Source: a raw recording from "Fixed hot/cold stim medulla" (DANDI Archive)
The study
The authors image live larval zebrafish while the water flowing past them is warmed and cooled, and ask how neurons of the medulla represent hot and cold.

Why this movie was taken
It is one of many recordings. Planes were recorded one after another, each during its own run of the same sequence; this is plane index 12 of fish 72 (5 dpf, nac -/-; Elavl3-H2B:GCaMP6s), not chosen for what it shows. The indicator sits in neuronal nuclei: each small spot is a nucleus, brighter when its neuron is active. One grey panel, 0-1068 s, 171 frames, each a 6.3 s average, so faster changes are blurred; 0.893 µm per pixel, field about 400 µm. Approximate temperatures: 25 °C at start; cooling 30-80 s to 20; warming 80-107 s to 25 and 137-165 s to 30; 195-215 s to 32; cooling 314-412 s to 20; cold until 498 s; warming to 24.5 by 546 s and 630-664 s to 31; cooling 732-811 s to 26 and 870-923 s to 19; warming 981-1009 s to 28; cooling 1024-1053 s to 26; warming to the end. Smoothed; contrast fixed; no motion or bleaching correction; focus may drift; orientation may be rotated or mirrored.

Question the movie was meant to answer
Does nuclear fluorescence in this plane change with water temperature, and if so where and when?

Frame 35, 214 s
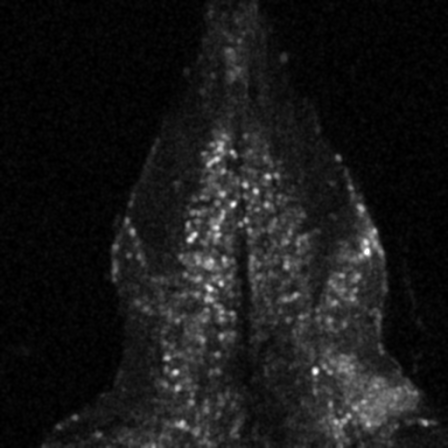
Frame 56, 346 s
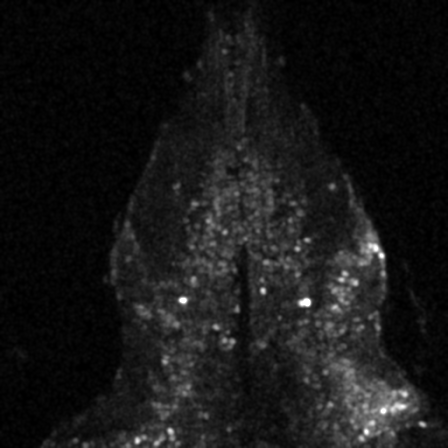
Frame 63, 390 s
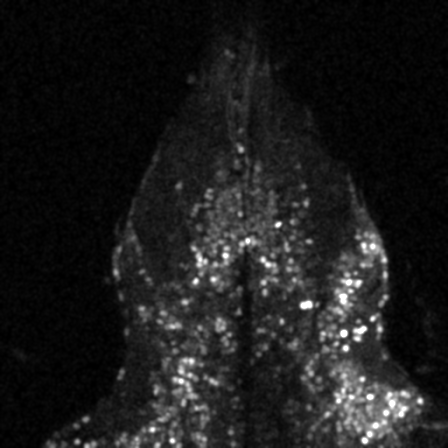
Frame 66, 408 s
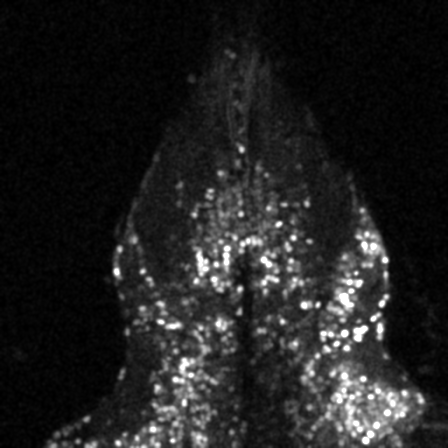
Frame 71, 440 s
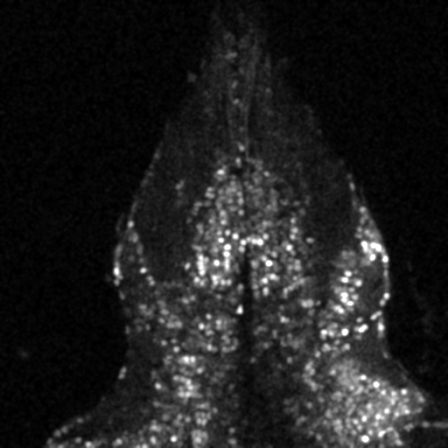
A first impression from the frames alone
One nucleus may mark most warming episodes, including two the notes missed. The notes credit this cell with brightening near 540, 653 and 999-1005 s. In the close-ups a fainter nucleus at the same place also stands out at 119 s (just after the 80-107 s warming) and at 151 s (during the 137-165 s warming). It is dim or not distinct at 239, 578, 609, 697 and 1037 s, although several of those frames have a similarly long cleft. Marking about five warmings from baselines between about 19 and 27 °C fits a response to rising temperature better than absolute heat. It would be the clearest warming-ON candidate in this plane. The 119 and 151 s signals are weak, and depth shifts with warming, so cell identity is inferred from position.

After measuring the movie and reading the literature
One hindbrain nucleus brightens during every water warming
In one larval zebrafish, one nerve-cell nucleus in the hindbrain brightened during all six complete warmings of the water, from cold, mild or already warm starting points, and faded when the water stopped warming, so it seems to mark the water getting warmer rather than how warm it is.

First the limits. Regression cannot separate this cell's signal from the focus shift that accompanies warming: surrounding anatomy predicts the trace with R2 0.67 and warming adds nothing. There was no constant-temperature flow control and no tail record, so the cause is untested. The cell could not be followed into other planes.

What is seen is solid. One nucleus to the right of the midline cleft brightens in 6 of 6 complete warmings, with peaks near 113, 157, 214-226, 534, 653 and 999 s, and is rising again when the recording stops. The reader listed about five; the missed one goes from 28.7 to 32 °C. It ranks first of 506 candidate nuclei for following warming rate (0.71). That value does not beat the single largest chance match among all nuclei and all time shifts (0.85), but after subtracting plane-matched quiet values its weakest warming still stands at 31.7, against at most 1.5 under time shifts.

Focus alone does not make it. At all six peaks, frames showing the same surrounding anatomy without warming give 25-38 on average instead of 68-132. Cooling carries the tissue through matching planes in the other direction, and there the nucleus stays at 12-45. Thirty neighbours hold their brightness, and none of 44 nearby candidates passes the same test. Plane probably still scales the amplitude: a quiet-frame model accounts for 31-44 of the 57-97 observed.

It does not report heat: it is nearly dark at 31 °C, and temperature predicts nothing. It is not only a rebound from cold, since three ramps start at 25-29 °C. Movement flashes coincide with three of six responses, but three have none, and the relation survives without flash frames (0.62). Nor is it a calibrated rate detector: the slowest ramp gave one of the largest responses, and the first response persisted on a 25 °C hold. 'Transient, warming-ON' is the fair name.

It is not unique. Five of 506 nuclei in this plane pass the corrected test, among them a stronger lateral one and a weaker one across the cleft, the reader's suspected partner. In other movies, fish 85 has six candidates on the uncorrected test, but the two examined were not clean; fish 95 and three other planes of this fish have none. So replication is not shown.

No source text was available and no paper was found. The nearest paper opened, on mouse insular cortex, reports warm responses that are mainly sustained and absolute. Heat-ON hindbrain cells in larval zebrafish are, from memory, already known. The sensible verdict is a clean new case of a known kind.

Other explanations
1. Focus shift during warming. Displacement dips with each ramp and regression fails to separate it; matched planes, cooling transits and 44 nearby candidates speak against it. As the whole cause about 0.07; partial effect on amplitude likely.

2. Absolute heat. Rejected: r 0.16, cross-validated R2 -0.04 (temperature) and -0.09 (above 28 °C). About 0.02.

3. Rebound from cold. Could explain 3 of 6 ramps; the other 3 start at 25.0, 28.7 and 25.7 °C. About 0.03.

4. Movement or swim drive. Field-wide flashes coincide with 3 of 6 responses (214-220, 534, 993 s); 3 of 6 (113, 157, 647-653 s) have none. Flashes at 823 and 924 s evoke little, one at 339 s a single-frame blip of 45. r stays 0.62 (0.55 plane-corrected) without flash frames. No tail record, so swim drive without visible movement is untested. About 0.1.

5. Flow or valve change. No constant-temperature flow control was available; cooling also uses flow and the cell is anticorrelated with it (-0.53). About 0.05.

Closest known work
Nearest opened: PMC9946826 (passages), two-photon imaging in mouse posterior insular cortex. Same: single neurons tuned to warming. Differs: mammal cortex; warm responses mainly sustained and dependent on absolute temperature.

PMC8374708 (passages), mouse lamina I projection neurons with ramps of varied rate and baseline. Same logic. Differs: heat responses mostly noxious-range and sustained; cold responses are the ones that adapt.

PMC8456632 (passages), zebrafish larval swimming and temperature; no neural result in the passages read. Its reference list names Haesemeyer et al. 2015 and 2018.

Haesemeyer 2018 is from memory the closest (heat-ON hindbrain types in larval zebrafish, some transient); not retrieved, a lead only.

Left as new against the opened papers: a medullary nucleus in larval zebrafish with a transient, not absolute, warming response across about 18.5-32 °C.

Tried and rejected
- Following the nucleus into z15 and z17: different anatomy.
- Separating plane from stimulus by regression: failed, anatomy alone 0.67 and warming adds nothing; replaced by matched frames and neighbour controls.
- Calibrated rate coding: no relation of amplitude to ramp rate over six ramps.
- Nucleus (403,408): passed the raw all-six test but fails plane matching (non-warming values up to 134) and is dropped.
- (377,386) is kept only tentatively: its plane matches are poorer (0.67-0.80).

Data handling: each frame averages 15 raw frames (6.3 s), so fast timing is unresolved and movement smears frames such as 992-999 s. Averaging could inflate or blur a single frame; it could not make six multi-frame responses on one spot with steady neighbours. It is a single optical plane, not a projection, and the whole run was used apart from the last 11 raw frames. The 8-bit fixed display clips, so large peaks may be underestimated.

